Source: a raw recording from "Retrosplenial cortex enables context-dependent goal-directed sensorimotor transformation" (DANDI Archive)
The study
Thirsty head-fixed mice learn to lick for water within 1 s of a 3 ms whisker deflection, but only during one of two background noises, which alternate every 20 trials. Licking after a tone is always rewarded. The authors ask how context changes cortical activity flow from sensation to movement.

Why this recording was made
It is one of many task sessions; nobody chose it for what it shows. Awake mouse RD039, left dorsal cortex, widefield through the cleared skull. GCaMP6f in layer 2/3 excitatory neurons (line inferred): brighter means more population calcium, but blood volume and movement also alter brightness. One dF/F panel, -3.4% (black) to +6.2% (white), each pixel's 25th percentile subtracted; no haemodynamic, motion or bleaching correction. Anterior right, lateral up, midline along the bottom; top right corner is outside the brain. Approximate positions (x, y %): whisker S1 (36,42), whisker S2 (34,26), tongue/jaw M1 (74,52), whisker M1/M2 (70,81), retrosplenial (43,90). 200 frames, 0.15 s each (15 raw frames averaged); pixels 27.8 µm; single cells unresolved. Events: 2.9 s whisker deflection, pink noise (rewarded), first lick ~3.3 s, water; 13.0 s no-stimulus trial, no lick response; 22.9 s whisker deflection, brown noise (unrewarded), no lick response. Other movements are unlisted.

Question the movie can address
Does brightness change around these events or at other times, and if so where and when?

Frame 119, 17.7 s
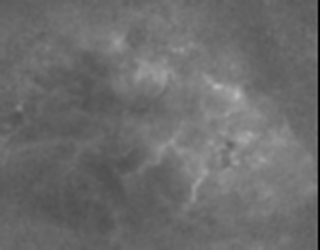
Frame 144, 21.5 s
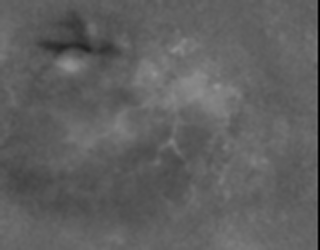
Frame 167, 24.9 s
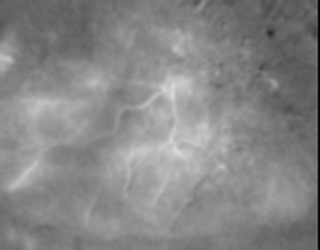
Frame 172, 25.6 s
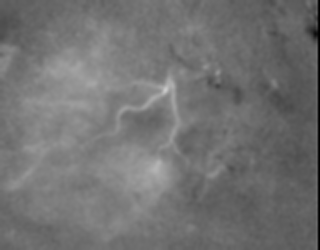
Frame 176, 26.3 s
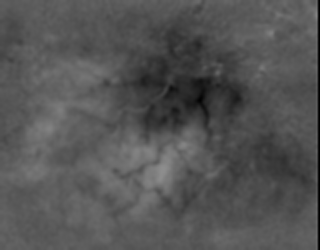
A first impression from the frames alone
Auditory-region vessel darkens while the main arterial tree stays pale: two opposite vascular states in the same frames. Seen: about 1 s after the 19.5 s auditory burst, a cross-shaped vessel darkens at that site, is darkest near 21.1-21.5 s and is still faintly dark at 22.9 s. Over the same frames the main tree is paler than tissue and becomes clearer. Known: active cortex dilates its own arteries with a lag of about a second. Inference: this is local functional dilation during a narrowed or low-volume state elsewhere. The opposite signs in one frame argue against a global brightness or focus change, and the darkness far outlasts the calcium burst. In the 6.9 s and 26.3 s episodes, by contrast, the whole tree reverses.

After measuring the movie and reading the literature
A vessel darkens after one auditory-area burst
In one event, a vessel over the hearing area of a mouse's cortex darkened about a second after a strong burst of activity there and stayed dark for about two seconds, as expected if extra blood reached active tissue, while the large vessels elsewhere stayed within their usual brightness range.

The decisive tests could not be run: no reflectance or vessel diameter, and no comparable auditory burst in 0 of 5 other movies. What follows is one event.

Just after 19.5 s a burst lights the auditory part of the window for about 0.4 s. A dark, cross-shaped vessel then emerges there. Relative to neighbouring tissue it goes from +0.16% to -1.08% at 21.15 s, is half recovered after 22.65 s, and is near zero by about 24.5 s. An outline drawn only on later frames still finds -0.92%. Moving the original outline to 388 other places never gave more than -0.40%, against -1.19% here. Image shifts were about a quarter pixel in the main interval. This part is seen.

The cause is inferred. The simplest account is that active cortex drew more blood into a nearby vessel, and blood absorbs the light. Place, delay and shape fit, and vessels darken in the GFP mouse without any calcium signal. Against it, the vessel's contrast tracks tissue brightness (r = 0.94), though it is about 1% lower than the usual relation predicts. A weaker burst at the same site at 13.2 s was not followed by it, so the count is 1 of 2. Of 24 other bursts, three preceded comparable darkening, all tied to whole-tree dark episodes. Artery and vein cannot be told apart.

The claim that the rest of the cortex was in the opposite state is weaker. The main tree does look pale, and five of six branches are paler than just before the burst; the sixth goes the other way. But five of six sit at or below their level in the first five seconds, and the rise began before the burst. The tree mean does not exceed its earlier trend; the main stem gives a mixed answer depending on the window. The display subtracts each pixel's 25th percentile, and the tree is dark for about a quarter of the clip, so its ordinary state appears pale. Nothing shows that it narrowed.

No event is listed at 19.5 s. The background must have changed from pink to brown between the trials at 2.9 and 22.9 s, and the paper reports auditory activation within 100 ms of such changes, apparently plotted in Figure 3-figure supplement 5A. The switch is the likely trigger, but its time is not given.

The paper mainly analyses the first 120 ms after stimuli, and I found no vessel result in it. The nearest opened study, PMC12119086, already shows vessel changes altering fluorescence in awake mice. What remains is one auditory-site illustration, useful mainly as a caution that signals a second or more after a strong burst may carry blood as well as calcium.

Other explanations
(a) Baseline subtraction makes the tree look pale: about 85% as the main cause of the opposite signs. Tree contrast was below -0.3% for 26.5% of the clip, so each vessel pixel's 25th percentile is set low. It cannot produce the auditory vessel's change in time.
(b) Tree constriction or blood steal linked to the auditory event: about 7%. FOR: five of six branches became paler than just before the burst. AGAINST: the rise started before it. At 21-22 s the tree mean (0.35) is not above the line extrapolated from 14-19.4 s (0.57) or from 16.4-19.4 s (0.42). The stem is mixed: 0.41, below 0.56 but above 0.27, with residual SD 0.16.
(c) Movement or focus: about 2%; shifts about 0.25 px in the main interval.
(d) Tissue effect: post-burst calcium undershoot or a larger local brightness fall, with the vessel outlined: about 12%. FOR: r = 0.94 with tissue. AGAINST: contrast is about 1% lower than the usual tissue relation predicts, with branches.
(e) A vein or dural vessel, not an artery: about 30%, undecidable here and compatible with hyperaemia.

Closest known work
Nearest opened: PMC12119086 (passages): GFP two-photon and widefield imaging in awake mice. Same: blood-vessel size changes alter fluorescence without calcium, stimuli evoke them, and they vary between regions. Differs: visual and motor events, averages, V1 and ACC.
PMC4517464 (passages opened): whisker stimulation in awake and anaesthetised mice. Same: total-haemoglobin rise with arterial involvement over the active region (the arterial map passage describes anaesthetised mice). Differs: reflectance, 16 s stimulus.
PMC7481125 (abstract only): stimulus-evoked pial artery dilation, awake mice, OCT. PMC8270975 (abstract only): vascular timing after single-whisker stimulation, anaesthetised.
PMC13313688 (source, opened): auditory activation at context change, no vessel result found.
Left as new: only a single auditory-site example in this dataset, no new principle.

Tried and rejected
Scan of focal bursts (an earlier version, a check, was cut off): 25 events including the auditory one; areas overlap tree vessels and movement, so it is a rough control. My first claim of matching tree slopes (0.105 and 0.103%/s before and after) is kept only as a coarse figure, because the slope depends on the window: 0.058%/s at 16.4-19.4 s. The auditory mask also dipped in the whole-tree episodes (-0.49% at 7.65 s, -0.31% at 12.3 s, -0.32% at 26.4 s), so mild darkening there is not unique to auditory bursts; no crisp cross was visible then. Same-mouse registration: shift 2.8, 1.8 px with error 0.38, so that negative is soft. Processing: averaging 15 raw frames limits timing to 0.15 s, clipping hides extremes, and percentile subtraction shifts each pixel by a constant. None could create a branching two-second change, but the subtraction can create the tree's pale sign. A single 30 s excerpt cannot show how often it happens.

